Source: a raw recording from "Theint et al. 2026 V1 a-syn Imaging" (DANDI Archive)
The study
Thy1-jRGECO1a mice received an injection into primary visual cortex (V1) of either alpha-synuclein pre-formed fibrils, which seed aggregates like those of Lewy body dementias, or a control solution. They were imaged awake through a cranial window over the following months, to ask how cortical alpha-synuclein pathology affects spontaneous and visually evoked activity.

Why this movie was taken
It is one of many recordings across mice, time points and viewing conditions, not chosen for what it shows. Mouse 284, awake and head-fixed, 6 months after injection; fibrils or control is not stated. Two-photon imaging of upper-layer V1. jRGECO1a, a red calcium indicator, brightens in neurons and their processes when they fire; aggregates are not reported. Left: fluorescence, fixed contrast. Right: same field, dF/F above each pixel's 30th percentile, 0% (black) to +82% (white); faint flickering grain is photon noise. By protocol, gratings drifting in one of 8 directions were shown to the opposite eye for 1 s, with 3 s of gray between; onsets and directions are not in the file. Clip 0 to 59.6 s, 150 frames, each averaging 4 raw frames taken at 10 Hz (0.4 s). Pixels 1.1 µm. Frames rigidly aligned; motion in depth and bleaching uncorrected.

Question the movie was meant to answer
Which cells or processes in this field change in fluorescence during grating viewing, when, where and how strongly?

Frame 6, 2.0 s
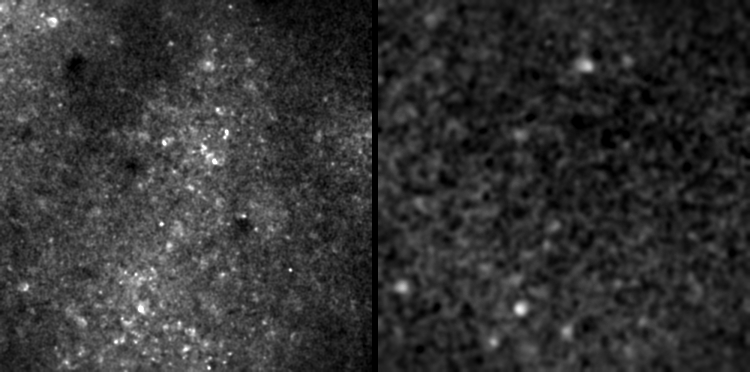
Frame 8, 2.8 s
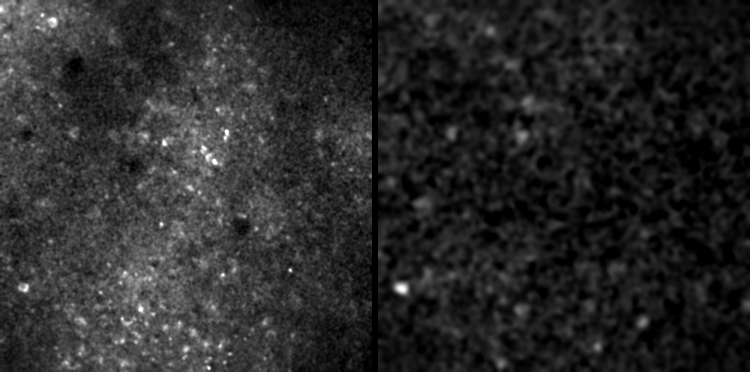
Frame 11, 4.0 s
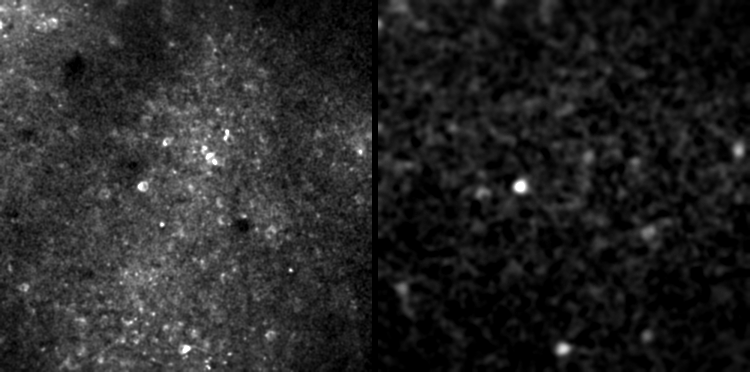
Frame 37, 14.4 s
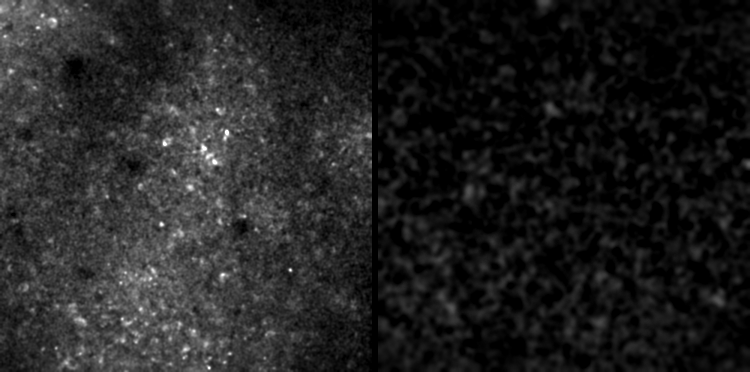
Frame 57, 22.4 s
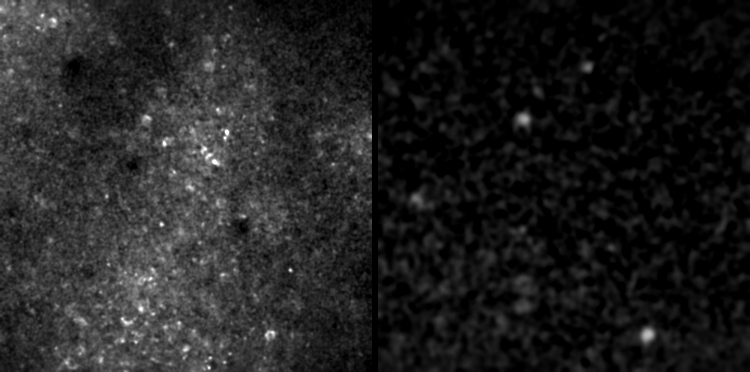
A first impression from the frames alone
The 4 s pulse seems to begin field-wide and finish as a lower-field patch, suggesting two components. Seen: one sample before the pulse (1.6, 45.6, 57.6 s) the dF/F lift is diffuse. At the pulse it is broad at 2.0, 10.0 and 22.0 s but already low and patchy at 34.0 s. One sample after it (18.4, 30.4, 42.4, 54.4 s) what remains lies mainly low in the field. The broad part largely vanishes between 22.0 and 22.4 s. Inference: a fast global component, such as leaked screen light or a brief broad input, may be followed by a slower local one carried by calcium in axons and dendrites. The notes treated this as one pulse with a spatial gradient. Separating the parts matters because only the slow local part has the kinetics expected of jRGECO1a.

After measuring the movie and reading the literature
Visual cortex pulse lingers in one patch
At the 4-second spacing used for the moving gratings, the background glow of one mouse's visual cortex brightened across the view, but rose higher and lasted a fraction of a second longer in the same lower part, in 15 of 15 pulses here and 14 of 15 pulses five months earlier.

Between the cell bodies of visual cortex lies neuropil, a haze of axons and dendrites whose fluorescence also rises with activity. In this movie it pulses every 4.0 s, the published stimulus period. The first reader thought each pulse starts everywhere and ends as a low patch, so that it has two sources.

What cannot be tested comes first: there are no stimulus times, laser-off control, retinotopic map or depth-motion record, and the source preprint could not be read.

What is seen: one sample after the peak the lower field is above the upper in 15 of 15 pulses, beyond 2000 random alignments, with any cell mask tried. The two time courses are not scaled copies. The second part is small, 8.6% of folded variance against 87%. The same mouse shows it five months earlier in 14 of 15 pulses, with a matching map (r 0.84), but not in its one black-screen movie. Two of three other mice show a field-wide rise and dip, without this measured patch; one shows no reliable lock. The claim therefore covers one mouse.

Several results go against the reader. The pulse favours the lower field from its start, and at 1 month the lower field leads. The lower-minus-upper difference lasts about 1 s in both movies, so the patch spans the pulse rather than following it. In this movie, a single gradient-weighted pulse plus a field-wide drop fits without a separate fast part; at 1 month a brief common rise is simpler. And the kinetic argument fails: half-decay of this indicator in this mouse type is 110-180 ms, so both parts fit calcium.

Is part of it screen light? In this movie, perhaps: the upper pulse adds a near-constant raw amount to dim and bright neuropil, and four vessel gaps rise 0.89 as much as their surround. Against this, the lower patch is largely additive too, the upper pulse is shorter than a 1 s grating, and seven vessel gaps in the 1-month movie rise only 0.58 as much. Light is not needed for the pattern but may contribute here; a flash under 0.5 s is not excluded by duration.

The best account is a neuropil response about 1 s long in a fixed patch, with a field-wide change that rises briefly, drops after the peak, or both. Retinotopy, local drive, depth motion, blood volume and suppression are all untested causes. Four-frame averaging limits timing to 0.4 s but cannot by itself make the regions differ in shape.

Coherent grating-driven neuropil is known in V1 (PMC5519560). What remains is a modest, one-mouse case of a stable, longer-lasting patch.

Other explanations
1. One gradient-weighted pulse plus a field-wide negative event (depth motion, blood volume or suppression), with no separate fast part: about 40%. It overlaps the best account and cannot be excluded in this movie. For: whole-field dips in 284, 323 and 432, and a loss of fine contrast in the 1-month dip. Against: the 1-month onset.
2. Screen or other stray light: about 20% as a contributor in this movie, under 10% as the whole fast part. For: upper peak adds about 6.3 raw units whether F0 is 105 or 198, while off-pulse changes scale with F0; 5.0 of 5.4 units fall in the additive part; 4 vessel gaps rise 0.89 (CI 0.77-1.01) of their surround against a brightness ratio of about 0.55. Against: in the 1-month movie 7 gaps rise only 0.58 (CI 0.49-0.71); the upper pulse is shorter than a 1 s grating; the lower patch is also mostly additive (9.3 of 14.3 units), as out-of-focus neuropil would be. A flash shorter than 0.5 s is not excluded by duration.
3. Out-of-focus cell bodies rather than neuropil: about 10%. Stricter masks leave the effect unchanged, but blur from depth remains possible.
4. Raster delay: under 3%; it is at most 0.1 s and moves onset and end the same way, whereas the lower field starts no later and ends later.
5. Bleaching, noise, normalisation: under 2%.

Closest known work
PMC5519560 (passages opened), the nearest: two-photon neuropil responses to gratings in mouse V1. Same: reliable grating-evoked neuropil signal, coherent over the field, with a spatially uniform part and slow fall-off over 200 um; vessel lumens used to check spread. Differs: OGB/GCaMP6s, 500-600 ms gratings. Left as new: a fixed patch with a longer time course, seen 5 months apart in one mouse.
PMC6181368 (passages opened): Thy1-jRGECO1a in V1 with gratings, half-decay 110-180 ms. Same indicator and promoter; somata.
PMC5669491 (abstract only): recounts dye imaging in which local stimuli activate cortex beyond their retinotopic footprint. Differs: voltage dye, local stimuli, a model.
PMC11002944 (abstract only): evoked neural and hemodynamic responses in mouse visual cortex; relevant to the dip.

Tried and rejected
Light step lasting a 1 s grating: too long for the upper pulse. Light as the general cause: 1-month vessel gaps do not follow their surround. Random alignment: beyond 2000 null draws. Somatic leak through the mask: unchanged with stricter masks. My first statement that onset is equal in both movies: withdrawn, the lower field leads at 1 month. Direction effect: pulses 8 apart correlate weakly (upper -0.09, lower 0.34, n=7), uninformative. Fine-structure gain per frame and vessel gaps one sample after the peak: too noisy.
Averaging: 4 raw frames per sample blur timing to 0.4 s and can set apparent widths, but cannot make two regions differ in shape apart from a raster lag of at most 0.1 s. The dF/F panel's clipping at zero hides the upper undershoot and exaggerates the vanishing by eye; the raw-unit measurement does not depend on it. The excerpt is 15 pulses of a longer recording.

